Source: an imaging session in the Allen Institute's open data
# One branch leans to the body, another to the movie: glutamate at thirteen sites in mouse visual cortex

The mouse in this session never ran. It sat on its wheel, watched a movie and shifted its weight every few seconds. At one spot on a neuronal branch in its primary visual cortex, almost every one of those fidgets raised the glutamate signal. At the next spot along, less than two micrometres away, the same fidgets turned it down, a contrast that movement of the tissue may enlarge but does not seem to explain. Neither spot detectably followed the movie. A second branch at almost the same depth behaved the other way round: it followed the movie, weakly, and on average took little notice of the fidgets.

These are thirteen sites, watched for eleven minutes in one animal. They show how different the messages arriving at neighbouring points in visual cortex can be. They do not show how common this arrangement is.

## The system and the experiment

A neuron in the upper layers of visual cortex receives thousands of excitatory synapses. Its inputs come from nearby cells, from layer 4, from the thalamus and from distant cortical areas. When a spike reaches one of these synapses, it may or may not release a packet of glutamate. The receiving cell's firing blends all these messages, so telling them apart means watching the synapses themselves.

The sensor iGluSnFR4f makes this possible. It sits on the cell surface and flashes green when glutamate binds. Its developers report that it can detect single vesicles in the living brain and that its flash decays in about 26 ms (Aggarwal and colleagues, Nature Methods, 2025).

Here a fast two-photon microscope scanned narrow strips around labelled dendrites more than 200 times a second. The two fields lay 185 and 191 µm deep, in layer 2/3 of a four-month-old wild-type male. The session was a sensor test, with no task. The mouse saw 30 s of grey, then two showings of a five-minute "zebra noise" movie of shifting black and white stripes, then grey again, of which 43 s were imaged. Three seconds of stray light reached both the microscope and the screen's light sensor, and showed that their clocks agreed to about 10 ms.

The wheel made fewer than two net turns in the whole recording. There were 74 clear fidgets that began from rest. A typical one rocked the wheel by 5 degrees and lasted 1.2 s.

No video of the body or eye was available, so fidgets are known only from the wheel, and arousal cannot be separated from movement. A red voltage sensor was also imaged, but it gave no usable voltage signal on these branches, and no trace from the cell body was available. What follows concerns input alone.

## Glutamate arrives in brief flashes on two short stretches

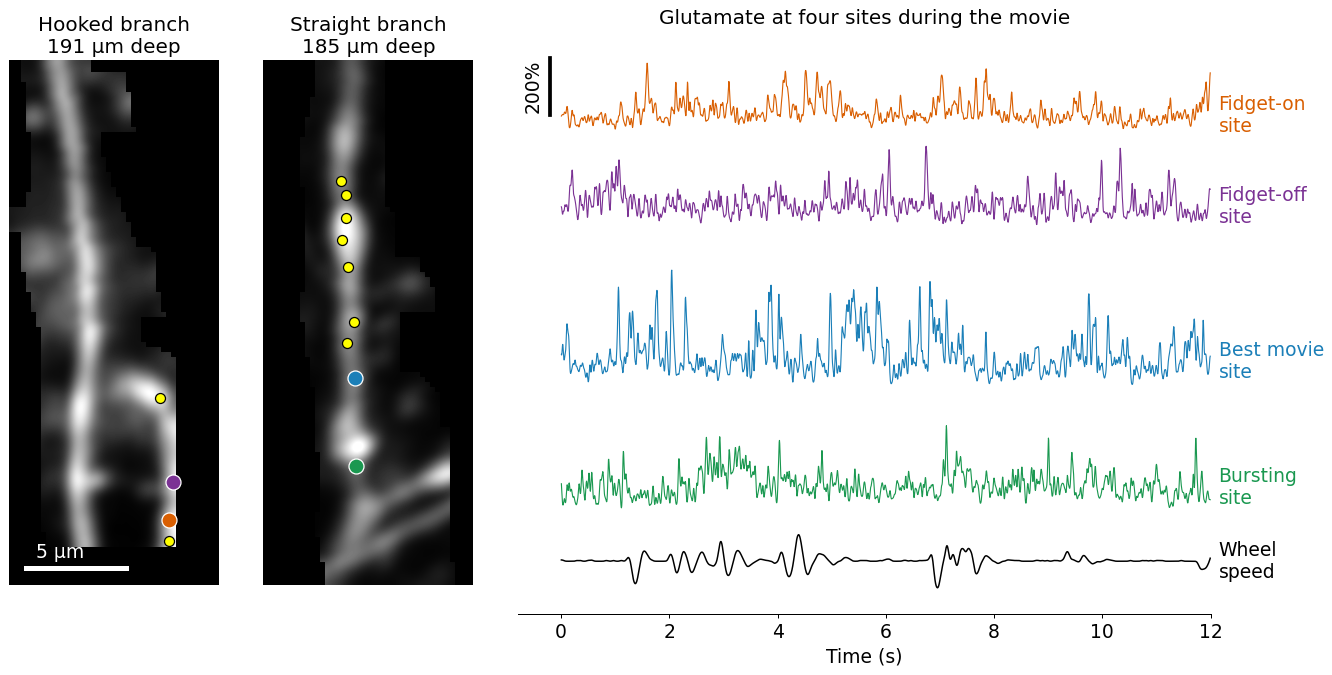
The active sites, marked by dots, lay on two short stretches. Four sat along 7 µm of a hooked branch, at the lower right of the first image. Nine sat along 14 µm of a straight branch, typically 1.3 µm apart. Each site probably corresponds to one synapse or a few. More than 100 µm of other dendrite yielded no convincing sites, although much of it was as bright. Weak or rarely active synapses there would have been missed.

A site produced a median of 0.5 clear flashes per second, with a range of about 0.3 to 1. Photon noise alone would give about 0.02. Only the largest flashes stood clear of that noise, so these rates are lower bounds and the size of a typical release is unknown. The tail of a flash decayed with a time constant of about 32 ms, close to the sensor's known speed.

Sites differed in how their flashes were grouped. At the most even site, one flash said nothing about the next half second. At the most bursty, another flash was four times likelier than usual in that time. This may reflect the firing habits of different axons, but slow swings in brightness also bunch flashes, and a spot with no convincing glutamate signal bunched as much.

On the straight branch the sites lay on the shaft, not on visible spines. That is unexpected for a pyramidal cell, which takes most of its excitation on spines. Inhibitory interneurons take it mainly on the shaft: electron microscopy in mouse visual cortex found 8 to 16 excitatory shaft synapses per 10 µm near their cell bodies (Hwang and colleagues, Cerebral Cortex, 2020). The straight branch had about six active sites per 10 µm in its active stretch, but fewer than two over the whole 50 µm in view.

One guess is therefore that it is an interneuron dendrite. Spines pointing above or below the shaft would look much the same, however, and a labelled axon cannot be excluded. The hooked branch is harder to read, because the edge of the strip cuts it lengthwise and its curved tip could itself be a spine. The experimenter assigned both fields to one neuron, but this branch cannot be traced to that cell.

## A fidget turns one site up and its neighbour down

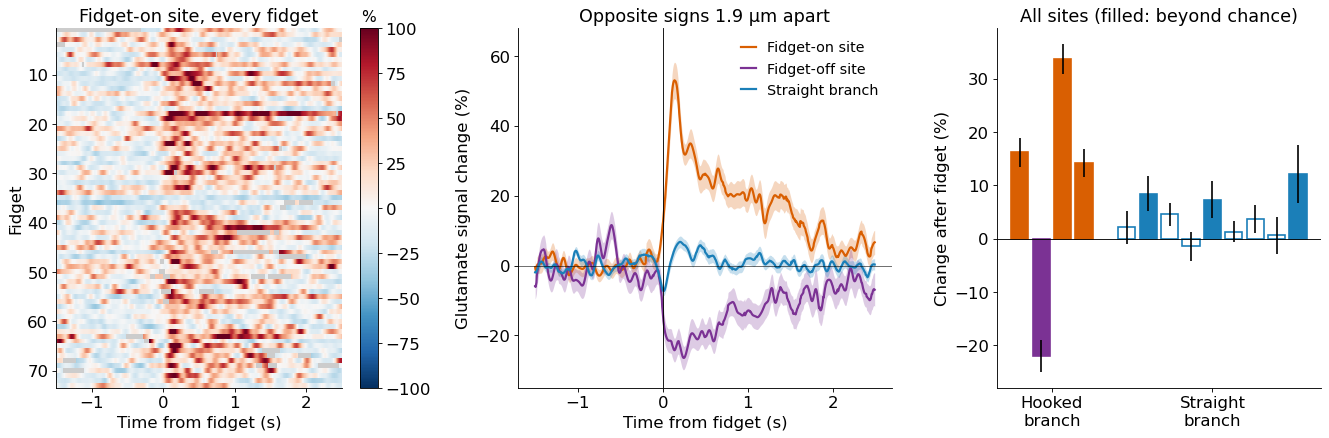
All four sites on the hooked branch responded to fidgets, each well beyond what randomly shifted fidget times produced. The strongest, the fidget-on site, brightened by 34% on average between 0.1 and 0.6 s after the wheel began to move. It rose on 69 of the 73 fidgets recorded there, and its clear flashes went from about 0.4 to 3 per second. The response reached half its height at about 50 ms and peaked near 125 ms, at a little over 50%; counted from the wheel's first faint tremor, both came some 40 ms later. It was still raised more than a second later.

The fidget-off site, 1.9 µm away, dimmed by 22%. It fell on 61 of the 73 fidgets, and its flashes dropped from 1.2 to 0.3 per second. The other two sites rose by 14% and 16%. The first adjoins the fidget-on site and may borrow some of its light. The second lies 6 µm away and was slower, reaching half height at about 130 ms.

The straight branch responded far less, by 4% on average, with three of its nine sites beyond chance. Across each whole field, green light rose 3 to 4% relative to red. A fidget thus seems to add a little glutamate overall, and that small total hides large changes of both signs at single sites.

Cell bodies are known to show a similar split. In a large survey of mouse visual cortex, about 26% of neurons were excited by startle-like fidgets and 21% were suppressed (Ramadan and colleagues, eNeuro, 2022). The simplest explanation here is that axons from cells of both kinds end side by side. They could be local, or come from the thalamus or motor-related cortex. The fidget-on response does not seem to need a patterned image sweeping across the retina, because it averaged 36% on six fidgets made in front of the grey screen.

Tissue movement is the serious rival. Fidgets shifted the brain about 0.3 µm in depth and briefly dimmed both colours. The fidget-off site's dip began with that jolt, so its start may be mechanical. The hooked branch also lies at the edge of its strip, where shifts matter most. Three observations argue that much of each response is nevertheless glutamate:

- On 29 occasions the measured depth shifted as much while the wheel was still, and both sites then rose by less than 10%, with no opposite signs. Conversely, the third of fidgets that barely changed the depth still gave +24% and −22%.
- With the tissue's position at each moment discounted, the responses were still +21% and −20%. Discounting its movement just before and after as well left about +15% and −12%, a harsh test because that movement also marks the fidget itself.
- The fidget-on signal became spikier relative to its mean, and the fidget-off signal smoother. A simple change in brightness predicts the reverse.

One observation gives no such comfort. Red light at the two sites moved with the green, by +23% and −12%. Red also follows green flashes when the mouse is still, probably because the sensor's light leaks into that channel, so it cannot settle the matter. The signs of the responses are more secure than their exact sizes.

## The movie reaches the other branch, faintly

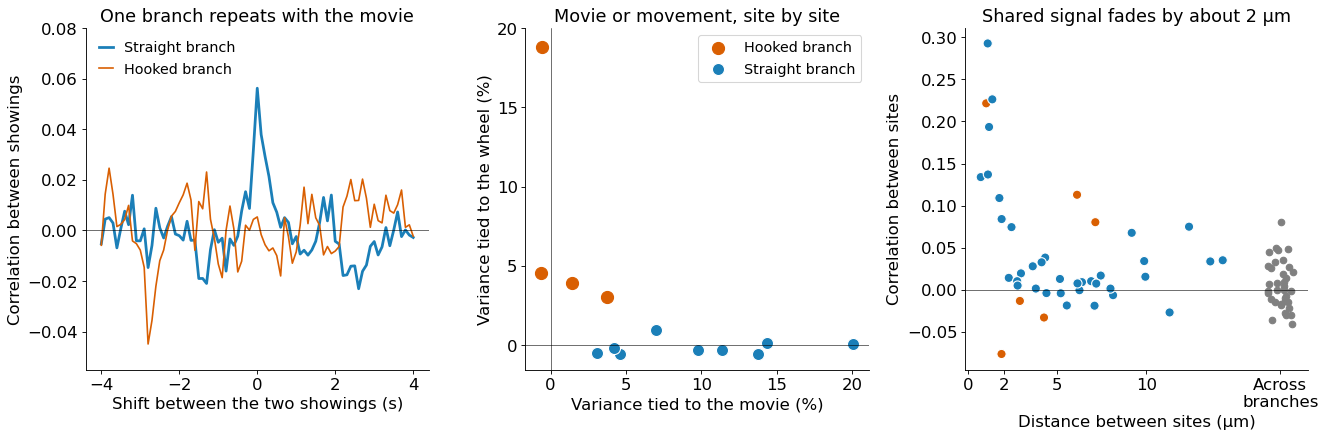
A site driven by the movie should do the same thing at the same moment in both showings. All nine sites on the straight branch leaned that way, and about five did so beyond chance. Their average correlation between showings, measured in tenths of a second, was 0.056. That is small, but about eight times the scatter found when the showings were misaligned. It faded within about half a second of misalignment.

The repeat was not produced by the mouse moving at the same points in the movie, which it did not do. Most of it, 0.044, remained when only still moments were compared. A trace of screen light seems to have reached the red detector, but the repeat was absent from the red light at these sites and survived when signals common to the whole field were discounted.

Once photon noise is set aside, the movie accounted for about 10% of the fluctuation at these sites. The best movie site reached 20%. Its thirty largest peaks in one showing came back at only about a fifth of their height in the other.

The movie also seemed to add little to the amount of input. Sites on this branch gave 0.53 clear flashes per second during the movie and 0.45 during grey, a difference within chance. The best movie site may be an exception, as its rate on grey was less than half its rate in the movie. With only 70 s of grey, this comparison is rough. It suggests that the movie mainly changed the timing of releases in inputs that were already active.

Weak repetition is what two chancy steps in series would produce. Cortical neurons fire differently on each showing of a stimulus, and their synapses release on only some spikes. Unmeasured eye movements would lower it further. The movie's frames were not available, so the features these inputs prefer remain unknown.

## The two branches carry different news

The middle panel above sets the two influences side by side, though they are measured in different ways. On the hooked branch, wheel movement predicted 3 to 19% of each site's fluctuation beyond photon noise, in stretches of time not used to make the prediction. The tissue motion that comes with it predicted about as much. No site there repeated with the movie beyond chance, and the average correlation between showings was 0.005. On the straight branch the movie accounted for 3 to 20%, and the wheel for less than 1% at every site. The hooked branch's sites stood at least as far above the noise on average, but a movie drive as faint as that of the weaker straight-branch sites could have been missed.

The division is not absolute, given the straight branch's small rise after fidgets and the early bursts at one of its sites, described below. And at every site, roughly four fifths or more of the fluctuation followed neither movie nor wheel.

If both branches belong to one neuron, that cell receives news of the body and news of the scene on largely separate stretches of dendrite. If they belong to two cells, the difference may be one of cell type. With one example of each branch, sorting by branch remains a hypothesis.

## Neighbours share little beyond two micrometres

Sites less than 2 µm apart had an average correlation of 0.15. For pairs 2 to 14 µm apart on the same branch it was 0.02, and for pairs on different branches it was about 0.01. A clear flash at one site appeared at about 9% of its size at sites within 2 µm, and at less than 1% further away.

So short a reach is what optical blur, perhaps with some spread of glutamate, would give. It says little about whether neighbouring axons fire together. Nor did the sites along the straight branch favour the same moments of the movie to any great degree. Among those at least 2 µm apart, one site's first showing matched another's second with a correlation of only 0.008, against 0.056 for a site with itself.

The straight branch therefore seems to collect largely separate streams. Summing wholly unrelated streams would make them no more repeatable, because signal and noise would grow alike. Yet the nine sites together repeated across showings at about 0.1, nearly twice the single-site average, though no better than the best site alone. That gain hints that the little they share about the movie adds up along the branch.

## Most responses last the session, and one does not

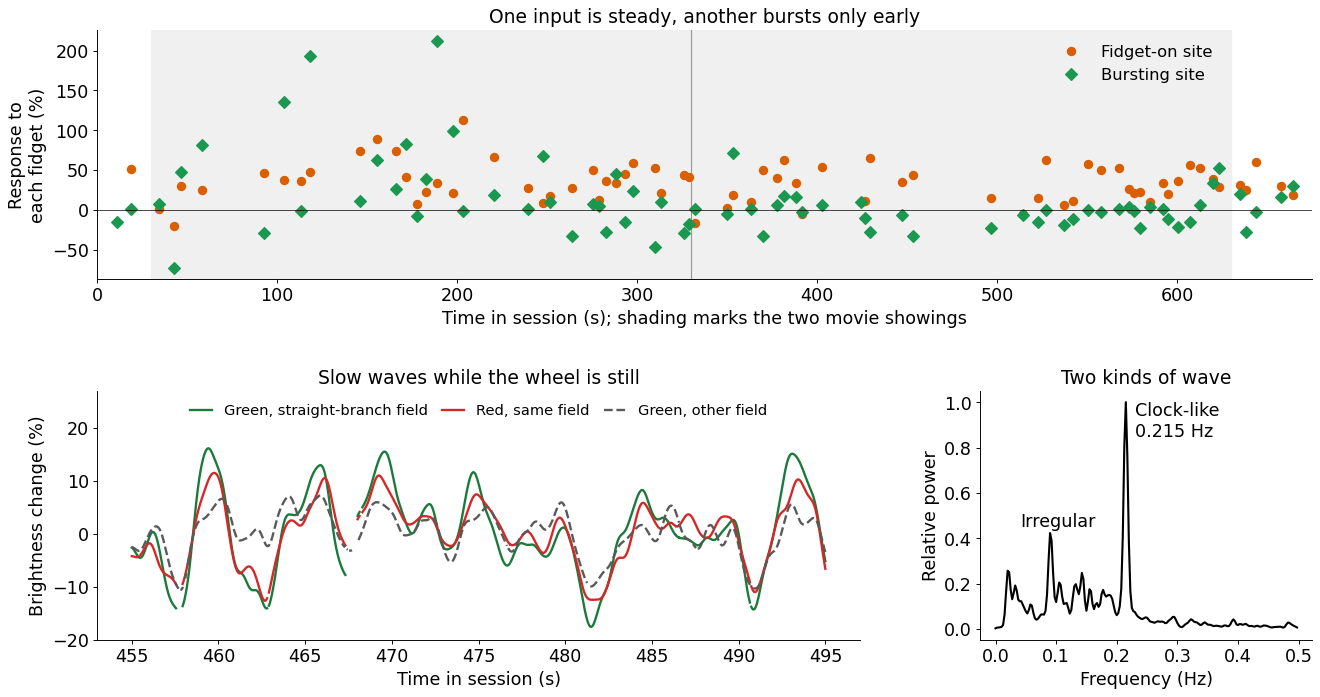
The fidget-on site gave +39% in the first half of the session and +30% in the second, and the fidget-off site gave −26% and −18%. Neither change exceeded the variation between fidgets. Both sites also brightened for unexplained spells of tens of seconds, the fidget-off site nearly doubling, but their responses were the same outside those spells. The straight branch repeated about equally well in the first and second halves of the movie, at 0.060 and 0.051, although single sites varied widely.

The ranking of flash rates was moderately similar in the two showings, with a correlation of about 0.6. That need not mean that busy axons stayed busy, because the highest rates belonged to the brightest sites, where flashes are easiest to see.

The clearest change lay at the end of the straight branch's active stretch. In the first 200 s, this bursting site answered 6 of 18 fidgets with rises above 75%. The largest tripled its brightness for half a second. None of the 56 later fidgets drew such a response, though two came close, and their average effect was near zero. Its clear flashes fell from 0.7 to 0.2 per second.

An axon that signals startle or alertness, and falls quiet as the mouse settles, would behave like this. That is a guess, and the 200 s boundary was picked after the fact. A red speck beside the site also faded by about half over the session, so local bleaching or a change of focus could have contributed.

## The largest shared signal is probably not glutamate

Both fields brightened and dimmed together every five to eight seconds or so, as the lower panels show. The swings spanned about 27% of mean brightness in the straight branch's field and 15% in the other. That is several times the whole-field response to a fidget. The two fields correlated at 0.87, and green and red within a field at about 0.9, with red swinging far more than leakage from the green sensor would explain. The waves carried on through 40 s of stillness and did not repeat with the movie.

A signal common to both colours and both fields most likely arises in the path of the light. Blood vessels that widen and narrow are known to change the apparent brightness even of inert fluorescent protein in mouse visual cortex (eLife, 2025, PMC12119086). The irregular part of these waves, mostly between 0.07 and 0.2 Hz, would fit slow contractions of overlying vessels.

One part does not fit. A rhythm of 0.215 Hz, holding about a tenth of the slow variance, kept its beat for the full eleven minutes. Such regularity suggests apparatus more than arteries, and the source of neither part was identified.

The waves matter because they imitate shared input. Over one-second intervals they gave sites on different branches a correlation of about 0.08, most of which disappeared once they were allowed for. The fidget responses, movie repeats and neighbour correlations given above for individual sites already discount them.

## What this adds up to

Other work has established that movement signals are widespread among the neurons of mouse visual cortex. This session shows what they can look like at the point of delivery. They can arrive within about a tenth of a second of a small movement, appear with opposite signs two micrometres apart, and be about as strong at one site as this movie is at another. Whether a neuron keeps these streams apart or combines them into its own firing would take a voltage record from the same cell to decide.

